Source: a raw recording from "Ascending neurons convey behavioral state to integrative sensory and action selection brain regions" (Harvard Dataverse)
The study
A screen of ascending neurons, which project from the ventral nerve cord to the brain, in adult Drosophila. Axons were imaged by two-photon microscopy while the tethered fly behaved on a spherical treadmill, spontaneously or after CO2 puffs, to relate neural activity to behavior.

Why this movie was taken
It is one line of the screen; different lines label different neurons and are not controls for each other. Top: side camera, female fly facing right, scale unknown. Bottom: simultaneous cross-section of axons in the neck connective; cyan is OpGCaMP6f (calcium), red is tdTomato (activity-independent), whitish is both. About 0.18 µm/pixel horizontally, vertical scale unknown. White outlines and magenta numbers (0-3) are burned-in axon ROI marks and can hide axons. 300 frames at 30 frames/s, 0-9.97 s; the two-photon image updates only about 4.3 times/s. No puff is recorded. The window (seconds 28-38 of a 150 s composite) was picked automatically from fluorescence traces. The panel is noisy and compressed, not dF/F, so small changes may be invisible; black margins are probably padding or motion correction.

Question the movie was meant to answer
Does calcium signal in these axons vary with what the fly is doing, and if so, with which behavior?

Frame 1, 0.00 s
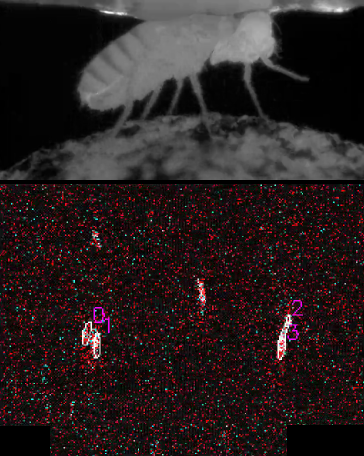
Ascending neurons carry information from the fly's ventral nerve cord, where leg and body movements are controlled and sensed, up to the brain. Their axons run through the neck connective, cut here in cross-section while the tethered female is free to move her legs on the ball. When an axon fires, calcium enters through voltage-gated channels and OpGCaMP6f brightens; tdTomato stays independent of activity, so it marks where the axons are and helps separate calcium changes from tissue motion. The experiment asks whether these axons report a particular action, such as walking, grooming or posture, to the brain. Because the indicator responds and decays more slowly than a spike, and the panel refreshes only about 4 times a second, single steps may not be resolved.

Axons 0 and 1 lie on one side of the connective and 2 and 3 on the other, probably left and right counterparts. Unnumbered labelled profiles lie near the midline and higher up. Calcium appears low: tdTomato dominates inside outlines 1 and 3, although the outlines hide much of 0 and 2. The fly stands with one foreleg extended forward off the ball and the other visible legs reaching down to it. One frame cannot distinguish a step from a reach or a held pose.

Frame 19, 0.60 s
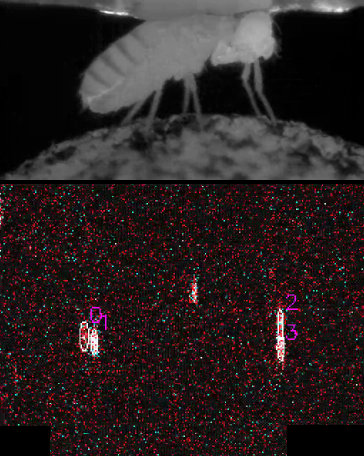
The fly is walking forward and then stops, so the foreleg held out at the start was probably in the swing phase of a step rather than a reach. A foreleg swings forward off the ball and is planted again about every 0.2 s, while the other legs reposition. The ball rolls backward beneath her overall, but rebounds forward briefly at about 0.2-0.3 s with both forelegs planted, so the thrust comes in pulses rather than evenly. By about 0.5 s both forelegs are planted and the ball has almost stopped. Motor circuits in the ventral nerve cord probably generate this stepping, and leg sensors report load and joint position back to them.

Axon 1 looks whiter from about 0.2 s and still does after she stops, which may mean calcium rose during walking and is decaying slowly. The evidence is weak: the connective shifts, with the midline profile fading and returning and the upper one disappearing, so axons are moving through the imaging plane, and the outlines add white. Axons 0, 2 and 3 show no clear calcium rise.

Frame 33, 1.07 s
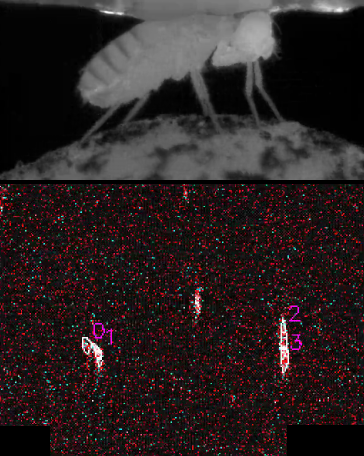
The fly resumes walking almost at once, so the earlier stop was a pause of a fraction of a second. One foreleg lifts forward at 0.67 s and is down again by 0.77 s. A foreleg then stretches far ahead at 0.83 s and is planted by 0.87 s, and another swing at about 0.93-0.97 s ends on the ball by 1.00 s. Middle legs swing forward between these steps and hind legs extend rearward as they push. The ball turns backward fastest at about 0.7-0.9 s, slows, then speeds up again at 1.07 s, so she pushes in bursts. Such coordinated stepping probably comes from leg circuits in the ventral nerve cord, with load and position feedback helping to time each swing.

Only two new images of the axons cover this bout. Axon 1 looks largely white in the first, then shows more tdTomato in the second while she is still stepping; axons 0, 2 and 3 show no clear calcium rise. This weakens the link between axon 1 and walking. In the first image a very bright profile also enters at the lateral edge beside axons 0 and 1 and then leaves, while the midline one disappears and returns. The connective is therefore shifting strongly as she walks, and slow or small calcium changes could be missed.

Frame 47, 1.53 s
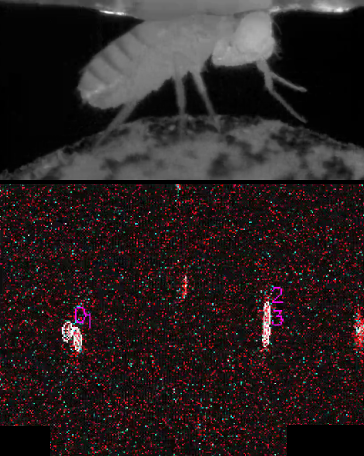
The fly stops walking again, but this time her forelegs keep moving. Until about 1.23 s she is still repositioning her legs, with a hind leg stretched rearward. By 1.30 s the hind leg has come forward, and from then on it and the middle legs stay planted, probably supporting her while the front pair moves. One foreleg lifts forward at 1.30 s and is planted beside the other by 1.37 s as the ball rolls backward a little, so this still looks like a last step. At 1.47 s a foreleg rises again, and by 1.50 s both are clear of the ball and held ahead of her head. This could be reaching or the start of foreleg rubbing; sustained rubbing has not been seen.

Neither new axon image shows a clear calcium rise accompanying the switch: axon 1 looks whitish in the first and shows more tdTomato in the second, and tdTomato remains visible in 3. The connective moves markedly, carrying a tdTomato-rich profile into view lateral to axons 2 and 3, so small changes cannot be judged.

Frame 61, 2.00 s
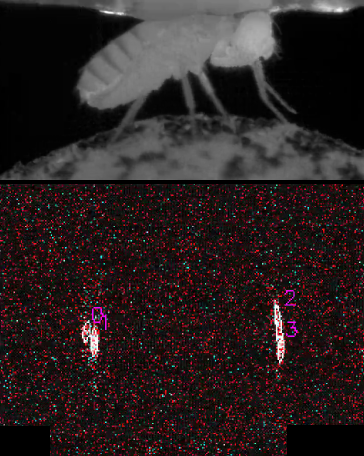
The fly keeps both forelegs clear of the ball and brings them together ahead of her head, which now favours a brief bout of foreleg rubbing over reaching for the ball. They part slightly and close again, at least twice, until about 1.87 s, then are lowered. By 2.00 s one is planted and the other hangs with its tip just clear of the ball. The images do not resolve repeated strokes, so a held pose remains possible. Her middle and hind legs stay planted, but their feet drift slightly forward with the ball, so she probably pushes it a little while they support her.

The first new axon image, taken with the forelegs up, shows a few GCaMP-bright pixels inside axon 2; the second shows none clearly. Axon 1 stays whitish, with tdTomato visible. Connective motion could explain both: a labelled profile appears briefly at the lateral edge beside axons 0 and 1, and the one beside 2 and 3 leaves view. No axon shows a convincing foreleg-related response.

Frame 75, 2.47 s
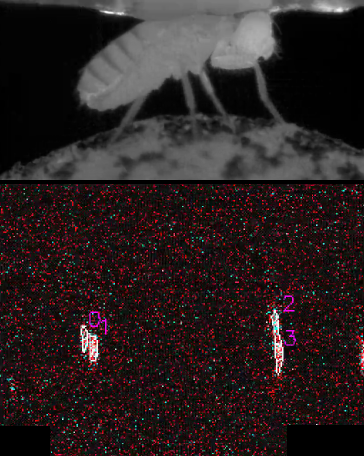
The fly settles into quiet standing. One foreleg is planted while the other stays extended ahead, its tip apparently just clear of the ball, until about 2.17 s. By 2.20 s it has been drawn back, and only one foreleg outline is visible, probably because the two legs overlap. The middle and hind legs hold their places and the ball is nearly still, so the leg muscles are probably maintaining posture rather than stepping.

Axon 1 looks whitish in the first new image, then shows more tdTomato in the second, taken during standing. Axon 0, dominated by tdTomato during walking, now has a slightly higher GCaMP-to-tdTomato ratio in both images (about 0.85, against about 0.75 before). Axon 2 follows in the second, where GCaMP-bright pixels appear inside it. Calcium may therefore be starting to climb in 0 and 2 as she comes to rest. The change is still small, however. The outlined axons shift between images, the midline profile fades, and a tdTomato-rich profile lateral to 2 and 3 returns, so movement through the imaging plane remains a good alternative.

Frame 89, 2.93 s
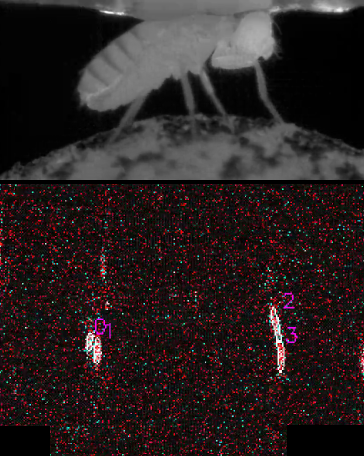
The fly keeps standing quietly. Every visible leg holds its place and the ball barely moves, so her leg motor neurons are probably supplying steady postural drive, with leg sensors still reporting load and joint angle. This is the longest rest so far and makes a useful baseline against the earlier walking and foreleg movements.

The slight rise in axons 0 and 2 is kept in both new images: their GCaMP-to-tdTomato ratios stay at about 0.83-0.91, compared with about 0.75 in 0 and 0.80 in 2 while she moved. Axons 1 and 3 still show clear tdTomato and no such rise. A difference between neighbours is easier to explain by calcium than by the whole bundle moving, but it is small.

A thin profile above axons 0 and 1 appears with faint tdTomato, then carries both reporters. Because both become visible there, movement into the imaging plane explains it better than firing alone. Axons 0 and 1 also draw closer together, so the connective shifts or deforms even without stepping, perhaps from neck or other internal movements that this view does not resolve.

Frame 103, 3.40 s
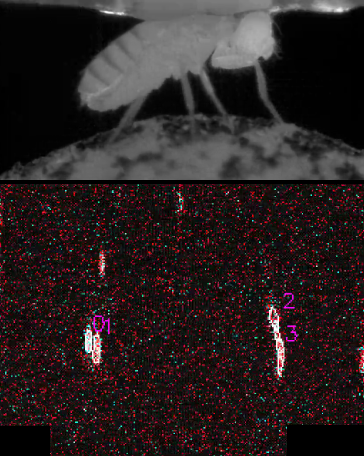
Axon 0 gives the clearest candidate calcium rise so far, yet the fly shows no visible action to go with it. She continues to stand, with every visible leg holding its place and the ball nearly still, so her leg circuits are probably still just maintaining posture.

In the first new axon image, axon 0 shows no clear rise. In the second, from about 3.23 s, its interior turns strongly GCaMP-bright while axon 1, right beside it, still shows tdTomato. That contrast between neighbours is harder to explain by both axons moving together into the imaging plane. It could reflect firing tied to something the camera misses, such as an internal movement or a far-side leg. Axon 2 shows tdTomato inside its outline and axon 3 does too, so no matching rise appears across the midline.

However, the connective also shifts: the thin profile above axons 0 and 1 fades, then returns with both reporters, and the midline profile reappears. With only one image, movement remains possible.

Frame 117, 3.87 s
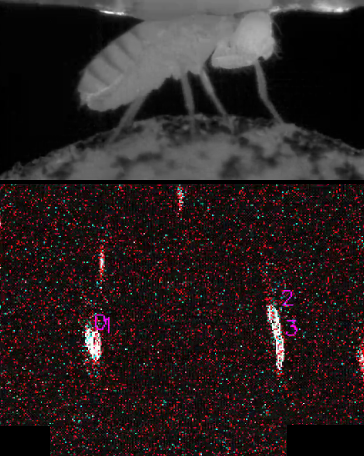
The rise in axon 0 holds while the fly goes on standing. With no visible step, reach or grooming movement, her leg motor neurons are probably still holding a steady posture against an almost motionless ball.

In both new axon images, GCaMP and tdTomato are about equally bright in axon 0 (ratio about 1.0, outlines included), well above the 0.66-0.84 seen while she moved. A change lasting across images is harder to dismiss as one noisy sample. Across the midline, axon 2 is also higher than before, at about 0.94, while axons 1 and 3 keep more tdTomato. Left and right counterparts often fire together in other neurons recorded in the neck connective (PMC6197219), so a shared rise in 0 and 2 would make sense if they are a pair. It probably reflects continued firing at rest, since OpGCaMP6f would otherwise decay.

The thin profile above axons 0 and 1 and the midline profile both vanish in the first image and return with both reporters in the second, so the connective is still moving. Axon 0 looks the same in both, which argues that this movement does not make it bright.

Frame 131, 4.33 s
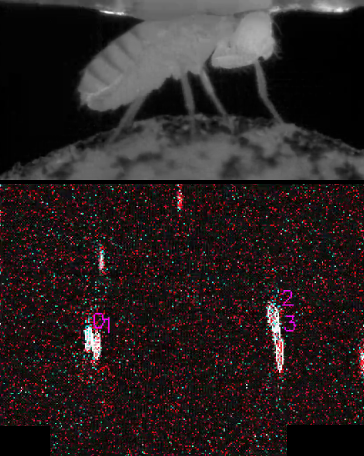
Axons 0 and 2 stay GCaMP-rich through continued rest. The fly keeps every visible leg planted on an almost motionless ball, so her leg circuits are probably still just holding posture.

Axon 0 has slightly more GCaMP than tdTomato in both new images (ratio about 1.02-1.05), and axon 2 stays near 0.95, while axons 1 and 3 show more tdTomato, most clearly in the second. Because the raised pair lies on opposite sides and each has a neighbour that lags behind, tissue movement or a change in laser power would not easily produce the pattern. Steady firing during standing is the simplest reading, although nothing shows that standing itself drives it.

The connective keeps moving although her legs do not. The thin profile above axons 0 and 1 and the midline profile are lost in the first image and return in the second, the same alternation as in the last two intervals. An internal rhythm could carry axons in and out of the imaging plane. The front gut and aorta are removed in this laboratory's published dissection (PMC6197219), so remaining abdominal or neck movements are likelier sources than the crop. About four images a second cannot give the true rhythm.

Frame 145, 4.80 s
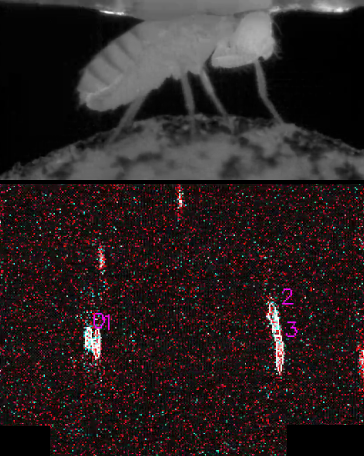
Axon 0 reaches its highest GCaMP-to-tdTomato ratio so far, about 1.1, while the fly is still resting. No visible leg leaves its place and the ball is nearly motionless, so her leg circuits are probably still holding posture. Axon 2 remains raised at about 0.94, while axons 1 and 3 keep clearer tdTomato.

Inside the connective, the internal movement goes on. The midline profile and the thin one above axons 0 and 1 vanish in the first new image and return with both reporters in the second, while the tdTomato-rich profile lateral to 2 and 3 remains visible in both. The tissue is therefore probably tilting or deforming, rather than leaving the imaging plane as a whole.

The high value in axon 0 coincides with the return of the profiles, so position could add to it. It cannot be the whole cause: axon 0 was equally raised with the profiles absent at 3.90 s and present at 4.13 s. Small calcium fluctuations on top of a sustained level are possible, with no visible action to match them.

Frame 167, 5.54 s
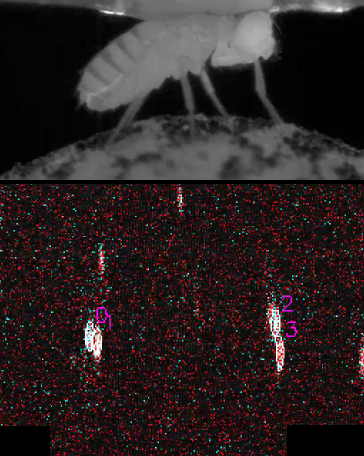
The fly goes on resting with axon 0 still GCaMP-rich. Her visible feet keep their places on a nearly still ball, so her leg circuits are probably still holding posture. Between about 5.1 and 5.3 s the visible foreleg bends very slightly at its middle joint and stays so, a small postural adjustment rather than a step.

The midline profile and the thin one above axons 0 and 1 disappear and return in strict turn across four new axon images, with axons 0 and 1 shifting at the same time. A body rhythm near this pace, or a scanning difference between alternate images, would fit. In a resting fly of another line, imaged at the same rate, the axons instead rise and sink over about 1.1 s, so scanning at this rate does not by itself produce alternation.

Axon 0 keeps a ratio of about 1.0 in all four images, whether the profiles are present or absent. Axon 1 does change: it is whitest in the first, and shows most tdTomato when the profiles return in the second. Axon 2 also swings, from about 1.0 to 0.8, so its calcium is harder to judge. Axon 3 still shows tdTomato.

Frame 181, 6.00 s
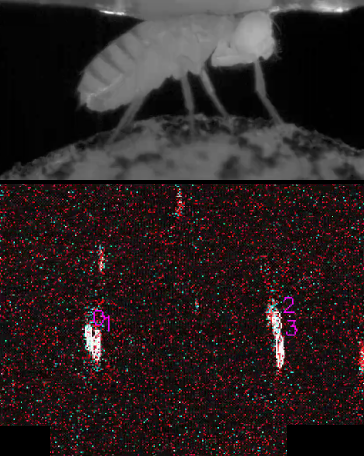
The fly is still resting, with every visible leg planted and the ball nearly still, so her leg circuits are probably just maintaining posture. She has now stood for more than three seconds. In other neurons, GCaMP6f signals from brief firing usually fall within about a second, so little calcium from the last walking bout should remain.

Axon 0 nevertheless stays as GCaMP-rich as before, at a ratio of about 1.0 in both new images. It cannot be a lingering walking response, because this axon was dominated by tdTomato during walking and rose only after she had stopped. Firing that continues at rest explains it better, although a slow change in resting calcium unrelated to behaviour is possible. Axon 2 is also above its walking level, at about 0.9. Axon 1 shows more tdTomato when the profiles return.

The midline profile and the thin one above axons 0 and 1 vanish, then return, keeping to the image-by-image alternation. Axon 3 shows tdTomato in the first image and looks a little whiter in the second, but 2 and 3 have also drawn closer together and their outlines have changed, so this is not a convincing calcium rise.

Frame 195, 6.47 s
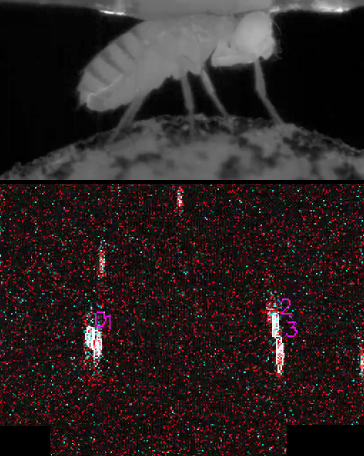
A left-right resemblance persists among the axons while the fly is still resting, with every visible foot in place on a nearly still ball. Her leg circuits are probably still only holding posture.

Axon 0 keeps about equal GCaMP and tdTomato in both new images, and axon 2 stays above its walking level at about 0.9, with faint GCaMP-bright pixels in the second. If 0 and 2 are counterparts, both may be firing steadily. A fixed difference between axons in their reporter ratio cannot explain it, since during walking axon 0 was no richer in GCaMP than axon 1. Axon 3 keeps clear tdTomato and marks the contrast best.

Axon 1 comes close to axon 0 in both images, so the contrast within that pair is small here; some rise in 1 is possible. In the first image the midline profile and the one above 0 and 1 are absent, and in the second they return, so tissue position may contribute to what 1 shows. A few seconds of one rest cannot show whether resting itself drives the signal.

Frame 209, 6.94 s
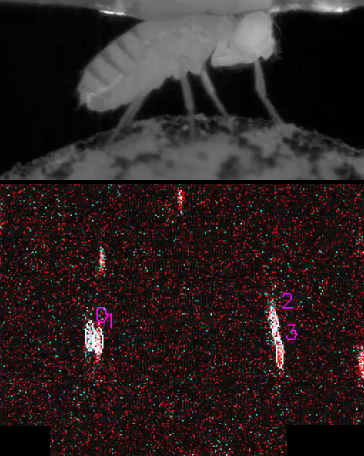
The fly is still resting: her visible feet hold their places on a nearly still ball, so her leg circuits are probably still only maintaining posture.

The raised calcium in axons 0 and 2 holds. Axon 0 keeps a GCaMP-to-tdTomato ratio of about 1.0 in both new images, and axon 2 stays at 0.90-0.95 with a few GCaMP-bright pixels. Axon 1 shows more tdTomato again, so it differs from axon 0 more than it did at 6.47 s, and axon 3 shows clear tdTomato throughout. The outer axon of the one pair and the upper axon of the other therefore stay raised together, while their neighbours fall back.

The midline profile and the one above 0 and 1 are absent in the first image and return in the second. Axon 0 barely changes between them, so sampling a slightly different plane does not make it GCaMP-rich. Noise can account for the small differences from image to image, but not for a level held this long. It still has no visible action to go with it beyond standing.

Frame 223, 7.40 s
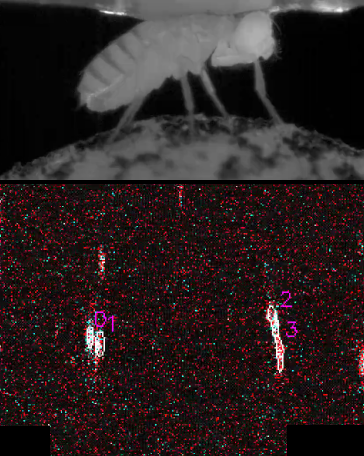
The fly is still resting, with her visible feet in place on a nearly still ball, so her leg circuits are probably still only holding posture. Axon 0 remains GCaMP-rich at a ratio of about 1.0, and axon 2 stays at about 0.9, so the signal that followed the end of walking is not fading.

In the first new axon image, the midline profile and the one above axons 0 and 1 are absent, and a faint profile carrying both reporters appears lateral to 0 and 1. A similar one appeared briefly while her forelegs were raised; seeing it at rest shows that the sampled tissue can change this way without a visible leg movement. It may be the counterpart of the tdTomato-rich profile lateral to 2 and 3. In the second image only a weak trace is left, and the other two return, the midline one only weakly.

Axons 0 and 1 draw slightly apart inside smaller outlines. Axon 1 shows more tdTomato than 0 in both images, and axon 3 shows the most tdTomato, so the contrast within both pairs continues through these shifts.

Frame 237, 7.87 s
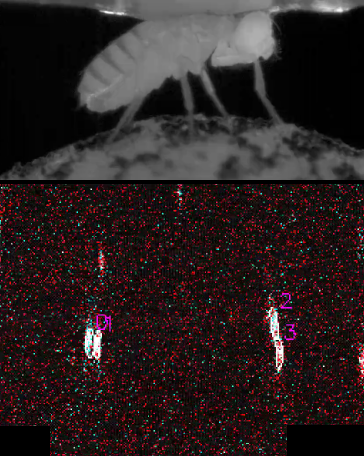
The fly is still resting, with her visible feet in place on a nearly still ball, so her leg circuits are probably still only holding posture.

Axons 0 and 2 remain raised. Axon 0 dips slightly in the first new image (ratio about 0.93), then climbs to about 1.08 in the second; axon 2 does the opposite, from about 0.99 to 0.91. The pair therefore shares a sustained level but not every fluctuation, and noise or tissue position may set the small differences. Axon 1 has clearer tdTomato at first and is whiter in the second, while 3 retains tdTomato.

The faint profile lateral to axons 0 and 1 now seems to join the image-by-image alternation. It is clear in the first image, when the midline profile and the one above 0 and 1 are absent, and is lost in the second, when they return. Structures trading places like this fit alternating tissue position or scanning better than firing, which would not remove tdTomato. No visible action accompanies any of these changes.

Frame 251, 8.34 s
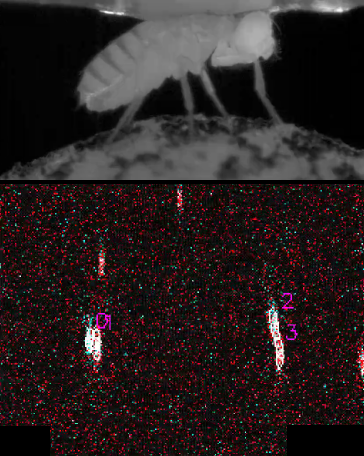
Axon 0 brightens further while the fly is still resting, now for about six seconds, with her visible feet in place on a nearly still ball. In the first new image its GCaMP-to-tdTomato ratio reaches about 1.2, the highest so far, and it is still near 1.07 in the second. GCaMP-bright pixels lie along its outer edge and just above it, while axon 1 shows more tdTomato. Across the connective, axon 2 stays at 0.92-0.97, with GCaMP-bright pixels near its top in the second image, and 3 keeps clear tdTomato.

A lasting difference in reporter ratio cannot account for this, because axon 0 was less GCaMP-rich than axon 1 while she walked. More firing in 0, added to a sustained resting level in both 0 and 2, fits better. What would drive it is not visible, since her leg circuits are probably still only holding posture.

The midline profile and the one above 0 and 1 again vanish, then return, while the faint lateral one does the reverse. The neighbour contrast appears in both phases, so this alternation is unlikely to be its cause.

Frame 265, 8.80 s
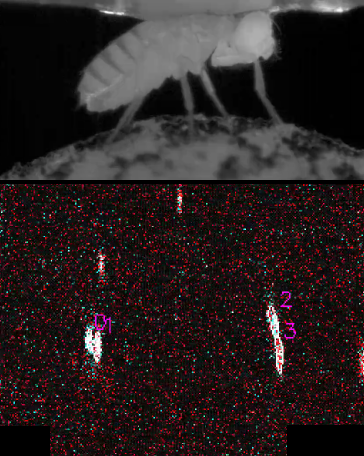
The raised calcium in axons 0 and 2 continues while the fly is still resting, with her visible feet in place on a nearly still ball. Her leg circuits are probably still only holding posture.

Axon 0 stays at a GCaMP-to-tdTomato ratio of about 1.1 in both new images, and axon 2 is at about 1.0, among its highest levels. Axon 1 is somewhat whiter than earlier, at about 0.9, so the contrast within its pair is softer although 0 is still ahead. Axon 3 keeps clear tdTomato in both. Because OpGCaMP6f would decay without further calcium entry, a level held for more than five seconds suggests that 0 and 2 keep firing, or that their resting calcium has shifted; the movie cannot tell these apart.

The midline profile and the one above 0 and 1 vanish, then return. The faint profile lateral to 0 and 1 is not clear when they are absent, so its place in the alternation is less regular than I suggested. No calcium change accompanies a visible action.

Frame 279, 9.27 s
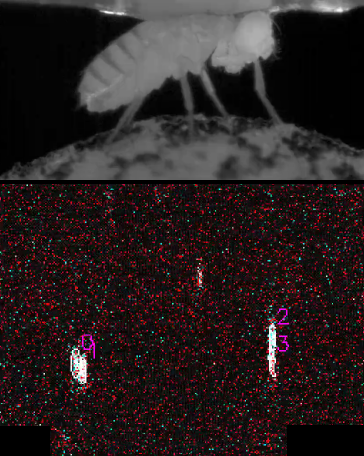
The fly's long rest ends with movement beneath her head, not with a step. Between 9.20 and 9.27 s, a lobed outline appears below the flat underside there, while her visible feet keep their places and the ball stays nearly still. This is probably the proboscis starting to extend, driven by head muscles under motor neurons in the brain; a shift of the bent foreleg partly hidden there is possible.

The connective moves at nearly the same moment. Axons 0 and 1 shift about 2.6 µm outward and also down in the section, 2 and 3 shift about 1 µm the same way, toward the midline, and line up more vertically, and the tdTomato-rich lateral profile leaves view. A profile near the midline lies much lower than before. This exceeds the earlier alternation and fits the movement pulling on neck tissue.

Axons 0 and 2 stay as GCaMP-rich as through the rest, at ratios of about 1.0, although 0 looks dimmer inside its outline after the shift. Axons 1 and 3 are somewhat whiter than usual in both new images. That begins before the mouthparts appear, so it is not clearly a response to them, and one displaced image at onset is too early to judge.

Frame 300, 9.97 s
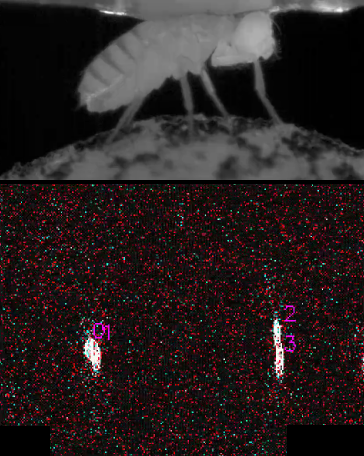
The fly completes a brief proboscis extension and retraction while standing, which rules out the shifted foreleg I considered at 9.27 s. The lobed mouthpart hangs furthest below her head at about 9.40 to 9.50 s, is withdrawing by 9.60 s and is folded away by 9.74 s. Her visible feet never leave the nearly still ball. No food is visible, so she probably extends it spontaneously, using head muscles driven by brain motor neurons.

The connective shifts back. The sideways displacement has already reversed in the image that appears at 9.50 s, with the mouthpart still nearly fully out, so the tissue may follow the extension stroke rather than the held position, although images 0.23 s apart cannot settle this. The axons stay slightly lower than before, and the tdTomato-rich profile lateral to 2 and 3 returns at the edge, then weakens. Movement of the head or neck may link the two.

Axons 0 and 2 remain GCaMP-rich throughout, while 1 turns tdTomato-rich at 9.73 s before whitening again. Axon 3 stays slightly raised. None shows a separate jump tied to the mouthparts. Across this excerpt, walking and foreleg movement bring no convincing rise, whereas calcium in 0 and 2 is higher during quiet standing and proboscis extension does not interrupt it.

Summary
Ascending neurons send axons from the ventral nerve cord through the neck to the brain. Firing admits calcium and brightens OpGCaMP6f, while tdTomato marks the axons regardless of activity. The fly walks in short bouts until about 1.23 s, with a pause near 0.5 s and a last foreleg step by 1.37 s. She lifts both forelegs together at about 1.50-1.87 s, probably a brief rub, and settles into standing by 2.20 s. Her leg circuits then probably just hold posture for seven seconds. At about 9.20-9.74 s she extends and retracts her proboscis without stepping. tdTomato dominates axon 0 while she moves (GCaMP-to-tdTomato ratio about 0.75). It climbs slightly from about 2 s, reaches about 1.0 at 3.20 s and stays there to the end, peaking near 1.2 at 8.10 s. Axon 2, across the midline, rises from about 0.80 to 0.90-1.0. Axons 1 and 3 change much less. Labelled profiles appear and vanish throughout, and the numbered axons shift, most strongly with the proboscis, so the sampled tissue changes as well.

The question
The movie answers it in part. Calcium varies: axons 0 and 2 are higher during quiet standing than during walking and the foreleg lift, which bring no convincing rise. Movement is a poor explanation, because axon 0 is equally bright in both phases of the alternation, its neighbour and axon 3 lag behind, and an unnumbered lateral profile keeps its ratio. Still, this is one passage from moving to resting, and the full rise comes about a second after she settles. A slow change unrelated to behavior would look the same. Many ascending neurons in this screen were reported to encode walking (PMC9605690); here 0 and 2 go the other way, but other passages of this fly are needed to decide. Proboscis extension neither clearly adds to the signal nor ends it. Outlines and noise compress the ratios and could hide small responses.

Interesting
1. Axons 0 and 2 rise together after she stops, while 1 and 3 lag. Counterparts on the two sides often fire together in other neck-connective neurons (PMC6197219), so 0 and 2 may be a pair signalling rest, or released from suppression during movement. I am fairly confident of the rise, less of its cause. Aligning many stops and starts, with motion-corrected ratios and single-cell labelling, would test it.

2. The connective moves with proboscis extension: axons 0 and 1 shift about 2.6 µm outward at 9.27 s, then return. Mouthpart movement may pull on neck tissue, or a head movement may accompany both. I am fairly confident of the timing, but it is one event. Many extensions could be aligned with tdTomato position, with and without the proboscis fixed.

3. Labelled profiles vanish and return in alternate images while the legs are still (about 3.2-9.0 s). This could be an internal rhythm or a scanning difference; in a resting fly of another line, imaged at the same rate, the axons cycle over about 1.1 s instead, which favours an internal source without proving it. Faster imaging with simultaneous recording of body movements, and scanning a fixed sample, would separate these.

